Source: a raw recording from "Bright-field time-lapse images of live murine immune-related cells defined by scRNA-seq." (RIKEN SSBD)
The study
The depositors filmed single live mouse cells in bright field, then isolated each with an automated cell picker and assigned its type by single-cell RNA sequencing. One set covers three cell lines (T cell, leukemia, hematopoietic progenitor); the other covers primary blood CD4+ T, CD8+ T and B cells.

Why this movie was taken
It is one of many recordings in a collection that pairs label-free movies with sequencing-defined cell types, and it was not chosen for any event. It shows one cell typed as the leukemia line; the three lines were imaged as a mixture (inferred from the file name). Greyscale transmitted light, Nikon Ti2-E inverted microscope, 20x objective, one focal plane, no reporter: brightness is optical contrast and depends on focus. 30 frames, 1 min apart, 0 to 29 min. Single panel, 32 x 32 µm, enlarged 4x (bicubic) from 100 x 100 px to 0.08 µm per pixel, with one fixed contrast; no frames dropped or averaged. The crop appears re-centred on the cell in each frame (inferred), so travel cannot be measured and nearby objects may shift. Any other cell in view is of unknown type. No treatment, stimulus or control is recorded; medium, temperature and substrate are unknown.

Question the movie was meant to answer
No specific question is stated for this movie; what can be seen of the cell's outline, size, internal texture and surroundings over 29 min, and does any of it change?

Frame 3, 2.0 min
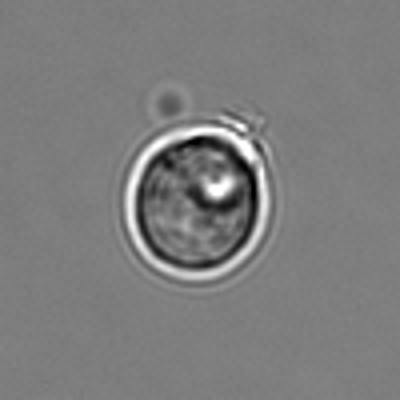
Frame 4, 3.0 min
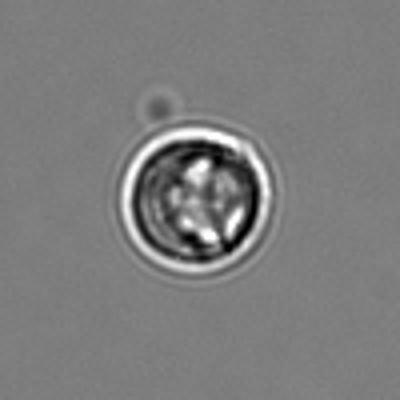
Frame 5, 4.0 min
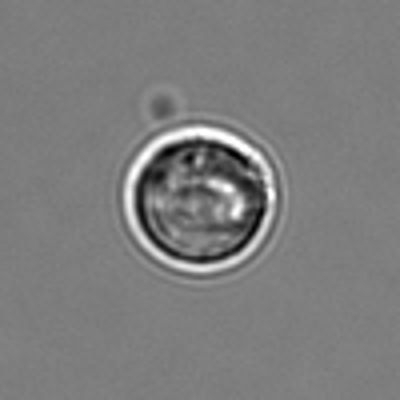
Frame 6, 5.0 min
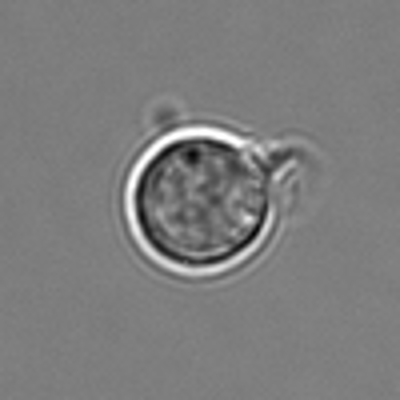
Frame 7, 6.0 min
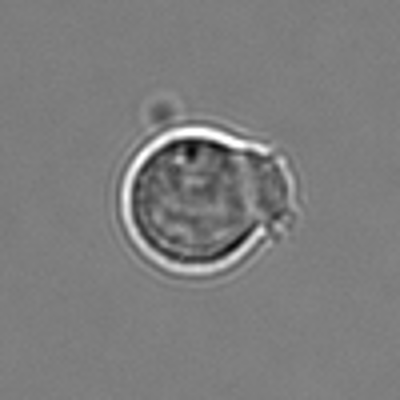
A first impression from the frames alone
The active site appears to sweep one way around the cortex for about 16 min, then drifts back the other way. Seen, from by-eye angles on the contact sheets: activity starts on the upper-right flank (1-2 min) and moves to the right side (4-7 min, corner at 9 min). It then lies at the bottom (10-11 min), lower left (folds inside the rim at 12-14 min), left (spike at 15 min) and upper left (one of three sites at 17 min). That is clockwise travel of roughly 250 degrees. From 19 to 23 min the site moves back from lower left through the bottom to lower right, and the veil at 26 min lies on the right. The notes call this wandering, but an ordered sweep with a reversal would be different. Known: circumferentially travelling blebs (circus movements) and travelling cortical actin waves occur in other rounded or blood-lineage cells. Inference: a travelling excitation, with recently active cortex refractory behind it, could steer each protrusion to the next stretch of margin. Against it: the lower-left knob at 8 min breaks the order, 17 min has several sites, 25 min steps back, and part of the path joins inner folds to outer projections. Slow cell rotation is a rival, although the notes found turns of only a few degrees at 7-9 and 20-21 min.

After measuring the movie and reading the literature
Active patch lingers and hops, no proven sweep
In one rounded mouse leukemia cell, brief projections mostly appear near where the last one was seen (17 of 24 steps) and sometimes far away, and an apparent one-way tour of the edge could not be told apart from random wandering.

First, what failed or could not be run. The ordered sweep needs directional persistence, and the tests did not show it. The random-walk test was not run on outer sites and inner folds combined. Fast imaging, an actin marker and more scorable cells were unavailable, so cause is untested.

Seen: the cell stays nearly round, radius 5.1-5.4 um, and repeatedly puts out veils, ruffles and spikes. Rim texture at strong sites rises several-fold to over tenfold above the frame median. The first reader's angles are broadly right; the ordered sweep is not established.

Scored automatically, the outer site stays at the upper right for 0-7 min. At 8 min it appears on the opposite side, at 9 min it is back, then at the bottom (10-11 min) and left (15 min). In 0-15 min, 7 of 11 steps are clockwise; in 17-28 min, 6 of 11 are anticlockwise. Net travel of 232 deg over 0-15 min is typical of the same steps with random signs (p 0.64). The clockwise stretch at 9-17 min joins projections to folds that have several peaks. The reader's path becomes significant only when the 8 min knob is dropped (p 0.003; with it 0.07).

Without peak picking, and against a local random walk, 1-17 min shows no clockwise bias (p 0.27-0.54; power 0.70-0.82). Shorter windows have power of only 0.34-0.65. Evidence on the other side: the inner folds lean clockwise in 10 of 10 leave-one-out runs, the reverse drift reaches p 0.055 at one lag, and the same-plate cell plate10_29 drifts beyond the null at one lag (p 0.002, uncorrected). Under the laxer time-shuffle null, several windows give p 0.004-0.02. Slow drift is therefore not excluded.

What holds is locality: 17 of 24 steps are within 45 deg and 5 of 24 exceed 90 deg (p 0.001 against shuffling); plate10_29 gives 15 of 22 (p 0.02). Within shorter windows the overlap is weaker (p 0.05-0.08). Near steps may be one lasting structure rather than new ones nearby. The interior turns 0-2 deg per frame, while an imposed 16 deg is recovered, so in-plane rotation is unlikely.

Re-centring and enlargement cannot create the pattern, since angles are measured from a rim fitted per frame. Single-plane, 1 min sampling can hide sites and alias fast travel.

The nearest opened paper describes Dictyostelium pseudopods: local succession interrupted by de novo sites. What is left as new is only a similar pattern in two rounded mouse leukemia cells. The record reports no such dynamics, and no source paper was found.

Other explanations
1) Ordered travelling excitation with refractory cortex behind it and one reversal: about 10%. For: folds plus projections at 9-17 min run one way; inner lean robust to leaving out a frame. Against: 0-7 min is stationary, 8 min breaks order, and recently active cortex is more, not less, likely to be active next minute over the whole movie (p<0.001); seconds-scale refractoriness is untested. 2) Whole-cell in-plane rotation: about 3%; interior turns 0-2 deg/frame with a working positive control. The bead is weak evidence: its gap to the rim varies 16-41 px and it may not be attached. Out-of-plane tumbling is untested. 3) Fast circus-like travel aliased by 1 min sampling: about 10%, untestable here. 4) Focus, crop or processing artefact: about 2%. Re-centring cannot make it, because angles are taken from a rim fitted in each frame and fitted centres differ by only about 10 px; bicubic enlargement is the same for all angles; no averaging was done; the bead's fixed angle argues against crop rotation. Single-plane imaging does hide sites above and below the rim, so gaps and hops may partly come from that. Remaining about 3%: other.

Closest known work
Nearest, PMC2668753 (opened): Dictyostelium pseudopods, mostly split at about 55-60 deg from the previous one plus occasional de novo ones in near-random directions. Same: local succession with sporadic far jumps. Different: crawling amoeba with alternating left-right bias, about 2000 pseudopods. Left as new: only that one or two rounded mouse leukemia cells show a similar pattern; no new mechanism. PMC3310873 (opened): model of excitable cortex with local memory, shorter-lived local inhibition and global inhibition, for crawling cells at seconds scale. PMC3914813 (opened): cites protrusions and lateral waves travelling around spreading cells. PMC3305346 (opened): curvature waves in non-adherent Dictyostelium at about 35 um/min, front to back on alternating sides; too fast for 1 min frames. PMC13400641 (opened): self-propelled actin assemblies arriving at the edge of adherent U251 cells. PMC5762918 (not opened, abstract): fast cortical waves in stimulated immune cells. Circus-movement papers: searched; none retrieved describes circumferential travel.

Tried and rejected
First kymograph: contaminated by rim-brightness asymmetry and the bead; replaced by angular high-pass texture with the bead sector masked. Outer-extent kymograph: noisy baseline, not used for tests. Time-shuffle null for direction: small p values in several windows, but it also gave p 0.001 and p<0.001 with opposite signs in plate10_29; a locally wandering site passes it too easily, so a random-walk null was used. That null was NOT run on the outer+inner combination, which had time-shuffle p 0.010-0.013, and it used outer-site templates for the inner folds. It pools steps from both cells, including the large steps. First rotation script failed and was rerun. Single-pair rotation estimates are unreliable when folds change the interior; only averages were used. The bead mask (225-279 deg) hides part of the upper-left rim. No multiple-test correction was applied.

